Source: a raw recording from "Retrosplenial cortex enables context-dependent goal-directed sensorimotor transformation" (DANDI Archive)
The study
Thirsty head-fixed mice learn to lick for water within 1 s of a 3 ms single-whisker deflection, but only during one of two background noises, which alternate every 20 trials. Licking after a 10 ms tone is always rewarded. The authors ask how context changes cortical activity between sensation and movement.

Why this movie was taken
It is one of many recordings, not chosen for what it shows, and may be uneventful. It shows the left dorsal cortex of awake mouse RD052 through the skull, by widefield fluorescence; single cells are not resolved. GCaMP6f in layer 2/3 excitatory neurons (line inferred) brightens with population calcium; blood volume and movement can also alter brightness. One dF/F panel: black -1.9%, white +6.5%, each pixel's 25th percentile subtracted, no haemodynamic or motion correction. Anterior right, lateral up, midline at bottom; the top right corner is outside the brain. 200 frames over 29.85 s, each averaging 15 raw frames (0.15 s); stated pixel size 27.8 µm, enlarged 2x. Brown noise (whisker unrewarded): whisker 2.9 and 16.4 s (first licks ~3.3, ~16.8 s, no water); tone 9.4 and 24.6 s (first licks ~9.9, ~24.9 s, water). Other movements are unlisted.

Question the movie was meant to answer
Does cortical fluorescence change around whisker deflections, tones and licks in this context, and if so where and when?

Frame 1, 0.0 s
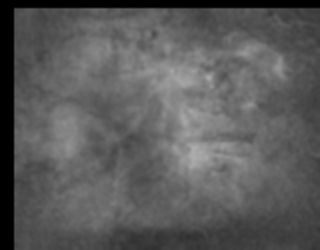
The dorsal cortex filmed here links sensation to action: barrel cortex and its secondary whisker area receive whisker input by way of thalamus, auditory cortex lies just posterior and lateral to them, more posterior cortex includes visual areas, retrosplenial cortex lies near the posterior midline, and frontal motor areas help plan and drive whisking and licking. Spikes in layer 2/3 excitatory neurons let calcium in, GCaMP6f binds it and brightens, and each pixel sums many cell bodies and processes. Because the calcium signal outlasts the spikes and each frame averages 0.15 s, millisecond order between areas will be blurred. Other work shows that a whisker deflection excites primary and secondary whisker somatosensory cortex and then whisker motor cortex (PMC8285666), while licking recruits wide motor and orofacial areas. The experiment asks whether context alters that route; here brown noise makes the whisker cue worthless, while the tone still pays.

No listed stimulus has occurred yet, but the cortex is not silent. Fluorescence is modestly above the low baseline in a central-lateral patch, close to tongue and jaw somatosensory cortex, a central frontal patch, probably motor, and a posterior patch, probably visual. This patchwork fits ongoing activity in an awake mouse, perhaps with whisking or posture changes. The fine streaks beside the frontal patch look like vessels, so blood volume or movement may contribute there. A bright anterolateral arc follows the rim of the brain, where a small shift of tissue could brighten it without any firing.

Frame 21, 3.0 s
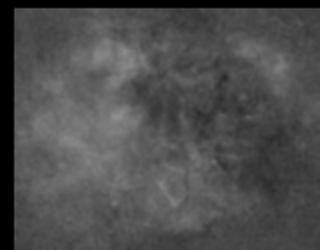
Before the whisker cue, lateral cortex fired in a series of brief local flares while frontal motor cortex quieted. Posterior, probably visual, cortex brightened by 0.6 s and stayed high to 1.5 s, then faded. Shorter flares came from barrel cortex at 0.9 s, tongue and jaw somatosensory cortex at 1.7 s, the anterior side of barrel cortex at 2.1 to 2.3 s, the strongest of them, and near auditory cortex at 2.4 s. With no listed stimulus yet, these are probably spontaneous events or follow unlisted whisking and facial movement. Their compact shape and speed favour calcium; blood volume may deepen the slower frontal dimming, since haemoglobin absorbs light and no correction was made.

The whisker moved at 2.9 s, and barrel cortex may be answering. Between 3.0 and 3.15 s fluorescence rises by about 1% in a narrow strip over the primary and secondary whisker areas, against roughly 0.2 to 0.6% in midline, frontal and tongue-jaw cortex. That place and delay fit sensory input, and the same strip brightens at a similar delay in another session from this mouse. The doubt is that the primary area had dipped one frame earlier and flared by itself 0.8 s before, so part of the rise could be ongoing activity. Frontal motor cortex shows no clear rise, and the first lick, near 3.3 s, has not happened yet.

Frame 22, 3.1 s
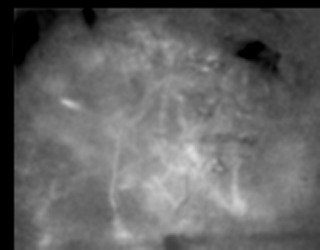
The mouse has probably begun to move between the whisker cue and its first lick, and the brain shifts under the skull as it does so. Within one frame, fluorescence rises across most of the dorsal cortex, by nearly 3% in medial frontal and central-medial regions that were dim before. Whisker-evoked spread into motor cortex, or preparation of the jaw and tongue shortly before lick contact, could each drive a broad calcium rise.

Much of this step need not be calcium. The sharpest changes follow vessels as bright lines, some with dark partners, and abrupt black patches appear at the lateral and midline edges, which neurons would not produce. In a calcium-insensitive GFP mouse from this study, frontal and midline fluorescence also jumps by about 2 to 3% in one frame before a lick, and the tissue between vessels brightens too; another study saw positive midline and frontal signals in calcium-blind mice, though smaller than calcium signals (PMC8285666). The diffuse rise is therefore not a safe sign of firing here. The strip over the whisker areas keeps rising, but more slowly than the cortex around it, so its sensory response can no longer be separated from the general change.

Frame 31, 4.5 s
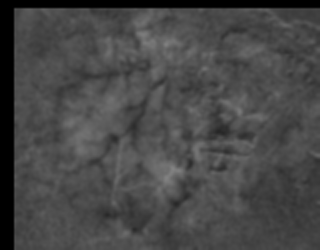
Lateral sensorimotor cortex builds up activity after the unrewarded first lick (about 3.3 s), then the whole field falls. Central-medial fluorescence peaks first, at 3.3 s, together with the start of displacement. Tongue and jaw somatosensory cortex, tongue-jaw motor cortex and anterolateral motor cortex keep climbing for another half second and peak at 3.75 to 4.05 s, and barrel cortex peaks at 3.9 s, almost 5% above its baseline. This smooth second rise grows while the displacement is steady or easing, so calcium is the better explanation: lick commands, tongue and body feedback and general movement could all sustain it. A full second after the cue, the barrel-cortex flare is too late for a direct sensory response, so self-generated whisking or other movement is likelier.

By 4.5 s most areas are near baseline, leaving weak central-medial and posterior patches. This fall over about 0.6 s suits falling calcium, perhaps as fruitless licking ends, joined by the first inflow of blood. The black edge patches vanish in stages by about 4.0 s, so brain displacement lasted less than a second. Some vessels that looked bright are now dark, as extra haemoglobin after the activity would make them, though residual displacement could also do this.

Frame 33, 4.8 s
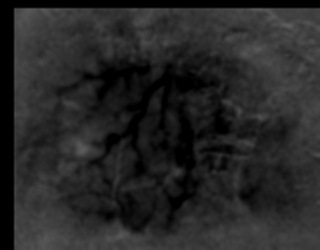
Blood volume now probably dominates the signal, as surface vessels fill after the burst of cortical activity. A branching vessel tree across central cortex darkens progressively over 0.3 s, and its branches stay in place without bright partners, which favours dilation over residual displacement. The branches diverge from lateral to medial, as middle cerebral artery branches do, so these may be dilating arteries; their apparent width is exaggerated where the signal falls below the display floor.

The delay fits: the broad rise began near 3.1 s, and calcium-blind cortex in another whisker-licking study showed negative signals about 1 s after a visual stimulus (PMC8285666). In awake mice, arterial dilation during movement depends on local neurons, notably nitric-oxide-making interneurons rather than pyramidal cells alone (PMC7556878). The extra haemoglobin absorbs excitation and emitted light, so the tissue between vessels dims too. A calcium-insensitive GFP mouse from this study shows the same dark tree and tissue dimming after licking, so blood is enough to explain it, though calcium may also still be falling. A small posterior patch stays relatively bright, perhaps with persisting visual-area activity, while the central-medial patch fades.

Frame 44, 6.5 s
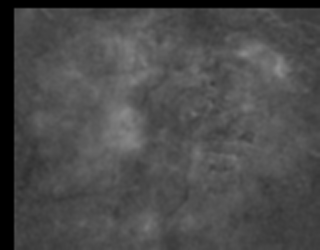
Blood volume probably peaks and then falls back as the arteries constrict, and the cortex becomes active again before any new listed stimulus. The dimming is deepest near 5.1 s, about 2 s after the broad activation began, and swallows much of the tissue between vessels, as expected if smaller vessels also fill; below the display floor its true depth is hidden. Anterior and lateral cortex recovers first and posterior-medial cortex last, while the artery-like branches narrow and fade by 6.2 s. Low calcium could have added to the trough, so the recovery may mix vessel emptying with renewed spiking.

New calcium activity is the likelier cause of the local brightenings. A lateral patch grows from 5.7 s, and a patch at the medial edge of barrel cortex emerges within 0.15 s by 6.5 s, far faster and more compact than the vascular recovery around it. Unlisted whisking or facial movement, or spontaneous activity, could drive them. The anterolateral arc that returns by 6.0 s is different: it lies along the rim of the brain, where the black patch stood during licking, so tissue settling back to its resting position explains it better than orofacial firing.

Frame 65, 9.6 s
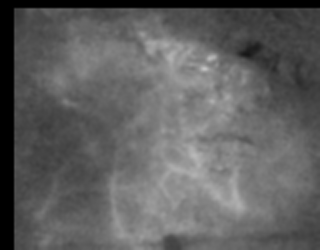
The tone probably reaches auditory cortex as the mouse begins its response. Between 9.6 and 9.75 s, 0.2 to 0.35 s after the tone, a focal spot at the atlas position of auditory cortex brightens by about 1%, while barrel cortex changes less. At the same time medial, central and frontal cortex brighten broadly, about 0.3 s before the first lick. The similar rise before the whisker-triggered lick suggests that preparing or starting a movement is common to both, with tone-evoked arousal a possible addition. Bright vessel lines, the returning dark midline patch and the anterolateral arc, which holds its shape to 9.45 s and then breaks up, show that displacement again contributes.

Before the tone, activity shifts among regions. The patch beside barrel cortex fades as a central-lateral, probably somatosensory, patch flares at 6.9 s; a posterolateral patch near auditory cortex appears at 7.5 s, then central cortex stays moderately bright. A compact posterior-medial population, perhaps trunk or medial parietal cortex, switches on at 9.15 s and peaks by 9.3 s at about 2.6%. It starts before the tone at 9.4 s, so spontaneous activity or unlisted movement must drive it.

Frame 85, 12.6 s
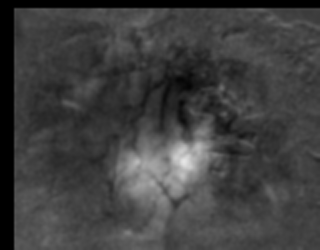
Sensorimotor cortex stays active through the rewarded lick (about 9.9 s) and drinking, and ends in the strongest local burst so far. At 9.75 s two compact patches brighten, one beside tongue and jaw somatosensory cortex and one in central cortex, perhaps forelimb; such focal growth favours calcium from movement commands and touch. Central-medial cortex, probably limb and trunk areas, dominates from 10.1 s. Lateral cortex falls sharply by 11.1 s, while the midline band and vessel lines stay bright and black edge patches come and go until 12.5 s, three times longer than after the unrewarded lick. Prolonged licking and swallowing would produce such repeated brain displacement, which inflates the midline signal.

Arteries probably dilate again: the lateral-to-medial branches darken from 11.1 s, about 1.5 s after the rise, much as in the whisker trial. Central-medial fluorescence meanwhile swings up and down, low at 11.4 s, high at 11.7 s, lower at 11.85 s. From 12.0 s it flares to the display ceiling, with a posterolateral strip near the secondary whisker area, and both weaken by 12.6 s. Such speed favours new calcium entry over blood volume. The flare comes as displacement ends, suggesting a posture change with whisking, but one trial cannot separate reward from movement.

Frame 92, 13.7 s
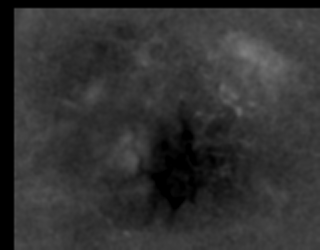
Central-medial cortex passes from calcium-dominated brightness to probable blood-dominated dimming. Its anterior half fades first, by 12.9 s, fast enough to suggest that spiking has dropped and GCaMP6f is losing calcium; a posterior remnant holds until about 13.5 s. Vessels forking from near the midline darken and appear to broaden by 13.2 s, then the tissue between them falls below the display floor by 13.7 s. Arterial dilation followed by filling of smaller vessels fits this order, about 1.5 s after the 12.2 s flare, although low calcium may add to it. The more lateral branches fade meanwhile, so blood volume probably recovers there first, as in the whisker trial.

Anterolateral cortex brightens at 12.9 s, amid embossed vessel edges that betray movement, dims, and brightens again at 13.7 s, when the edges are absent. Both brightenings occupy the rim of the brain that turned black during licking, so tissue settling back remains at least as likely a cause as firing in orofacial sensorimotor neurons.

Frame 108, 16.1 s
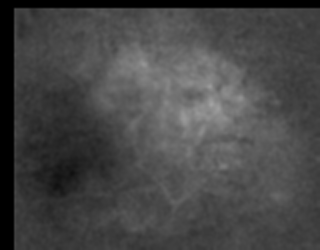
Activity shifts between regions, and frontal-central and lateral cortex are already rising before the second whisker cue at 16.4 s. The central-medial trough refills by 14.8 s, probably as vessels empty, while anterolateral and central-lateral cortex brighten by 14.1 s. Posterior, probably visual, cortex brightens too, in patches that are clearest near 14.3 to 14.8 s. Spontaneous activity or unlisted movement could drive both.

Posterior cortex then repeats the vascular sequence: its glow fades, branching vessels darken by 15.3 s, and the surrounding tissue is diffusely dark by 15.9 s. That lag of roughly 1 to 1.5 s suggests blood inflow after local firing, plus falling calcium.

Between 15.6 and 16.1 s a broad rise covers central-lateral somatosensory and adjoining motor cortex. Calcium from whisking or a posture change could cause it, but its diffuse extent does not prove that: in a calcium-insensitive GFP mouse from this study, cortex brightens as broadly and faster, with fine vessel lines standing out bright just as they do here, probably as vessels constrict. The anterolateral arc also fades, so slight displacement may contribute. This rise cannot be whisker-evoked, and any response to the cue must be judged against it.

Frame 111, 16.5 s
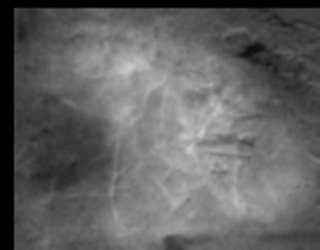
Whisker input has probably reached barrel cortex, while the mouse begins the movement that leads to its first lick at about 16.8 s. In the first frame wholly after the cue, from 16.5 s, fluorescence rises by about 1.3% in the primary and 1.0% in the secondary whisker area, while neighbouring auditory and tongue-jaw cortex gain only about 0.3%. The paired foci and delay match the first whisker trial, which makes a sensory response more likely than chance firing. However, lateral cortex was already raised at 16.1 s, and two trials with 0.15 s averaging cannot show how much of the rise the cue caused.

Medial frontal, probably motor, cortex was already climbing before the cue and steps up abruptly at 16.5 s, together with the midline. Cue-driven spread or lick preparation could both explain the step, and the tone trial's similar pre-lick rise favours a shared movement component. Brain displacement inflates it, as bright vessel lines and black anterolateral and midline patches return together. Posterior, probably visual, cortex stays comparatively dark, probably still held down by blood volume or low calcium.

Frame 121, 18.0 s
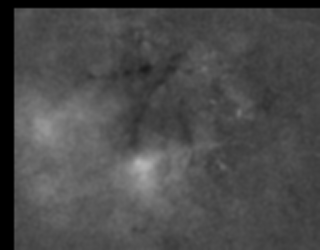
Frontal and midline cortex reach their peak at the unrewarded first lick, about 16.8 s, then activity contracts to two areas. Motor commands and tongue or body feedback probably contribute, but intense vessel lines, a midline band and black edge patches show displacement inflating the peak. It lasts under a second, as after the first unrewarded lick and much shorter than with water. The possible barrel-cortex response stops standing out by 16.8 s as surrounding cortex rises, but the whisker areas stay about 2% up until 17.5 s, so continuing movement or whisking probably holds them active.

Activity then moves backward and inward. A patch just medial to barrel cortex peaks at 17.1 s, after the displacement has eased; posterior, probably visual, cortex climbs from 17.2 s to a peak at 17.7 s; and central-medial, probably limb and trunk sensorimotor, cortex flares at 17.7 to 17.85 s. This is too late for direct whisker input, so continued movement is likelier. Both areas persist at 18.0 s, after the embossed vessel edges vanish, which favours calcium. Since no water came, persistent central-medial activity after licking does not require reward.

Lateral artery-like branches have darkened by 18.0 s, some crossing the whisker areas, probably marking renewed dilation.

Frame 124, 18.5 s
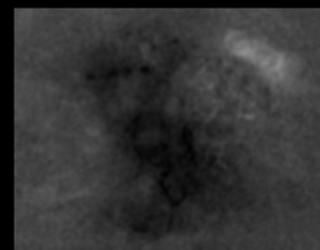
Central-medial cortex shuts down as blood probably floods the region, repeating the sequence that followed the earlier licks. Its flare weakens by 18.1 s and is nearly gone by 18.3 s, about the pace expected when spiking drops and GCaMP6f releases calcium. The posterior focus fades alongside it, so the activity that continued after the lick seems to end in both areas together.

The vascular change spreads from lateral to medial. Lateral branches deepen first, a fork near the midline darkens at 18.3 s, and tissue between the vessels follows by 18.5 s. Arterial dilation and then filling of smaller vessels, about 1.5 s after the broad peak, fits this order, and low calcium probably adds to the dimming.

The anterolateral arc returns over about 0.4 s and stands out by 18.3 s with its usual shape on the rim of the brain. This suggests tissue settling back toward its resting position rather than orofacial firing, although the black edge patch had already gone by 17.4 s, so the last part of the settling is slow.

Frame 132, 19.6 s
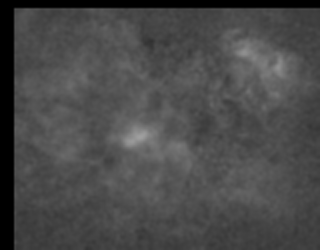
Blood volume probably passes its peak and drains, while new local activity appears before the tissue has fully recovered. The central-medial trough is deepest at 18.6 s, nearly 2 s after the first lick. The lateral branches then fade, and a medial remnant persists until 19.2 s, so recovery again runs from lateral to medial. Posterior-lateral cortex dims diffusely by 19.2 s, about 1.1 to 1.5 s after the posterior flare, as delayed blood filling would predict. Most of the darkness clears by 19.5 s; this last step is quick for vessel emptying, so a broad return of spiking probably contributes.

A small posterior-central population, perhaps trunk or posterior parietal cortex, becomes active by 19.2 s and brightens through 19.6 s. Its compact, diffuse-edged growth, without vessel outlines, favours calcium over displacement. It resembles the focus that emerged at 6.5 s, also about 3 s after an unrewarded first lick, but two examples cannot separate a shared after-effect from spontaneous activity or unlisted movement.

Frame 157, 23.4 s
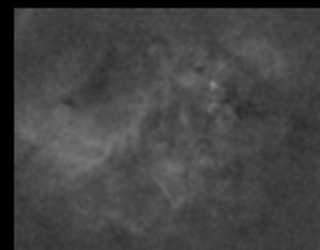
Posterolateral cortex fires a sharp, isolated burst between trials, then the cortex settles before posterior activity returns ahead of the tone at 24.6 s. The population beside barrel cortex first spreads forward and inward, peaks at 19.8 s and is silent by 20.3 s. At 20.4 s a crescent over auditory and adjoining posterolateral cortex jumps to about 3% within one frame and decays over 0.3 to 0.5 s, about as fast as GCaMP6f loses calcium after a brief burst. No cue is listed, and neither vessel outlines nor edge patches appear, so it is probably spontaneous, or follows an unlisted sound or movement.

Tissue beside the silent population darkens by 20.6 s. Delayed blood filling plus calcium loss fits, but this dimming eases by 21.2 s and partly returns by 22.2 s, so one vascular response does not explain it all. A thin curved line and a V near the midline stand out brightly by 21.6 s. They are probably vessels whose constriction reduces haemoglobin absorption; slight displacement is the rival.

Posterior, probably visual, cortex glows briefly near 22.0 and 22.5 s and again from 23.1 s, when a central-medial patch joins it. At 23.4 s the posterior glow is diffuse, probably calcium from spontaneous activity or arousal; its timing rules out a tone response.

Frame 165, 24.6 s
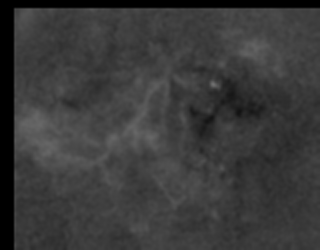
Posterior cortex fires in brief, shifting bursts before the tone, instead of holding one steady active state. The probable visual patch glows until 23.6 s, is gone by 23.9 s, returns more compactly at 24.0 s and fades by 24.1 s. A strip beside the posterior midline, probably retrosplenial cortex, then brightens with a small posterior-central focus, and weaker activity returns at the posterior edge by 24.4 s. Such diffuse, rapid changes favour short spiking bursts with quick GCaMP6f decay, probably spontaneous or tied to unlisted movement. The curved line persists after the neighbouring glow goes, supporting a vessel.

Blood volume probably rises in frontal-central cortex, where a branching dark pattern forms from 23.9 s and broadens through 24.6 s. No strong local burst precedes it, so arousal-linked or spontaneous dilation fits better than delayed inflow; slight displacement could contribute.

The tone is due now, but no broad rise has begun.

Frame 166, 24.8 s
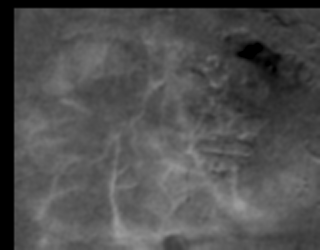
The tone has probably reached auditory cortex, and the mouse starts its response just before the first lick at about 24.9 s. In the frame that begins 0.15 s after the tone, a posterolateral patch at the edge of auditory cortex brightens by about 1.2 to 1.8%, while barrel cortex gains only about 0.3%. The first tone also brightened an auditory focus, whereas both whisker cues brightened a more anterior and medial pair over the whisker areas. The two cues therefore seem to enter the cortex at different places, although four trials are few and displacement begins in this same frame.

Diffuse fluorescence also rises across medial frontal, probably motor, cortex and along the midline. Such a rise has preceded all four licks, whichever cue came first, which favours movement preparation or onset, with tone-evoked arousal a possible addition. It is not purely calcium: vessels through posterior and medial cortex turn bright, embossed streaks appear frontally, and the anterolateral arc and a midline spot turn dark, and a calcium-insensitive GFP mouse from this study shows a similar frontal and midline jump before a lick. The frontal-central branching darkness breaks up in the same 0.15 s, too fast for vessels to empty, so displacement and rising calcium probably mask it.

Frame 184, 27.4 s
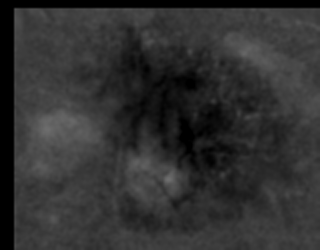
Central cortex is active as the mouse starts to lick and drink, then activity narrows to central-medial cortex as blood refills the areas around it. A central patch, perhaps forelimb, peaks at 24.9 to 25.1 s with the first lick and declines by 26 s. Medial frontal and midline fluorescence peaks later and stays high to about 26.3 s, with black edge patches throughout, so sustained displacement, probably from prolonged licking and swallowing, increasingly dominates. Tongue and jaw somatosensory cortex rises by only about 1%, much less than in the earlier trials, so the size of these responses varies from trial to trial. The displacement ends by 26.7 s.

Central-medial, probably limb and trunk sensorimotor, neurons flare from 26.6 s and peak at 26.9 s as the displacement releases, after a faint posterolateral strip like the one that accompanied the flare of the first rewarded trial. Similar timing there suggests a repeatable posture change or grooming-like movement as licking ends, though no behaviour is listed. Within about 0.5 s the flare shrinks, consistent with falling calcium.

Frontal-central tissue darkens from 26.6 s and deeply by 27.4 s, about 2 s after the peak, with a dark vessel fork crossing the fading patch. Arterial dilation plus low calcium fits again. A diffuse posterior patch, probably visual cortex, brightens at 27.2 s and now stands out.

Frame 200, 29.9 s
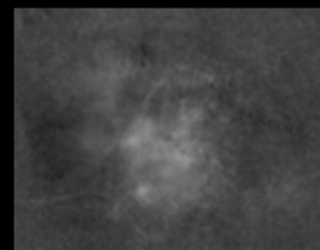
Blood volume probably peaks and drains once more, then central-medial cortex becomes active again without any listed cue or first lick. The central-medial flare is gone by 27.8 s, when frontal-central darkness is deepest, nearly 3 s after the rewarded lick. The trough then shrinks to a central remnant at 28.7 s and clears by 29.0 s, this time ending farther from the midline than after the second whisker trial. The anterolateral rim brightens at 27.9 s and fades by 28.7 s, as it did after the earlier licks, so settling of the tissue is still the simplest cause.

Posterior cortex glows again near 28.4 s and is dim by 29.3 s. Delayed blood filling may contribute, but most of the last drop comes within one frame, so loss of a residual calcium signal or a slight shift must share it. The patch beside barrel cortex that was active at 6.5 and 19.6 s becomes visible again by 29.0 s, and from 29.6 s fluorescence rises by about 2% over probable limb and trunk sensorimotor cortex within 0.3 s. Its compact extent, without black edge patches, favours calcium from unlisted movement or spontaneous activity, although vessel constriction may brighten the fine lines. Central-medial activation therefore does not need a listed cue or water, but because only first licks are listed, a link to licking cannot be excluded.

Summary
Dorsal cortex ran through repeated cycles in which neurons activated, blood probably flowed in, and the tissue recovered, on top of constantly shifting spontaneous activity. Layer 2/3 spiking loads GCaMP6f with calcium and brightens it; arterial dilation, driven by local neurons, then adds haemoglobin, which absorbs light and dims the signal. Each whisker cue was followed by a focal rise over the primary and secondary whisker areas (3.0 and 16.5 s), and each tone by one at or beside auditory cortex (9.6 and 24.8 s). Before every first lick, medial frontal and central cortex brightened broadly (3.1, 9.6, 16.5 and 24.8 s), probably as movement began, although brain displacement inflated each rise and could account for much of it. Activity then often narrowed to central-medial, probably limb and trunk sensorimotor, cortex (12.2, 17.8 and 26.9 s). Vessels darkened and surrounding tissue dimmed, with troughs near 5.1, 13.7, 18.6 and 27.9 s. Between trials, posterior, probably visual, cortex glowed in brief episodes (1.5, 14.4 and 23.4 s) and a posterolateral crescent including auditory cortex fired sharply at 20.4 s. By 29.9 s central-medial cortex was active again without a listed cue or first lick.

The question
Largely yes for where and when, less so for how much is calcium. After whisker deflection, fluorescence rose by about 1% in whisker somatosensory cortex within about 0.25 s; after the tone, by about 1 to 2% near auditory cortex within about 0.35 s. These places differ as the senses predict, and the whisker strip recurred in another session of this mouse, but spontaneous flares of similar size occur there, so two trials of each cue make this probable, not proven. Around all four licks, medial frontal and central cortex rose about 0.1 to 0.3 s before lick contact. That rise looked alike for both cues, which favours movement, yet a calcium-insensitive GFP mouse showed a similar jump before a lick, so its calcium share is unknown. Dimming was deepest about 2 s after the unrewarded licks and 3 to 4 s after the rewarded ones, when displacement lasted about 2 to 3 s instead of under 1 s, probably because drinking prolonged movement. Every cue was followed by a lick, and nothing here tests the effect of context, because only brown noise was recorded.

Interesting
1. Blood filling appears to follow local cortical activity, even outside trials: posterior cortex glowed at 14.3 to 14.8 s and was dark by 15.9 s. The GFP mouse shows the same dark vessel trees, so I am confident of a vascular part, less so of its share relative to calcium loss. Interleaved violet-excited GCaMP imaging or green-light reflectance would separate them.

2. Central-medial cortex flared about 1 to 2.5 s after three licks, rewarded or not, twice as displacement ended, and reactivated by 29.9 s. Flares this compact and strong did not appear in the GFP mouse. They may report posture change or limb movement. My confidence is good for calcium and low for the behaviour; paw and body video with motion-corrected imaging could test this.

3. Cortex was in different states when cues arrived: whisker cortex had flared by itself at 2.1 s, frontal-central fluorescence was rising at 16.1 s, and posterior cortex had just fired in bursts by 24.4 s. Such states might alter cue responses or licking. That is a guess; relating pre-cue activity, pupil size and whisking to responses over many trials, including misses, would test it.

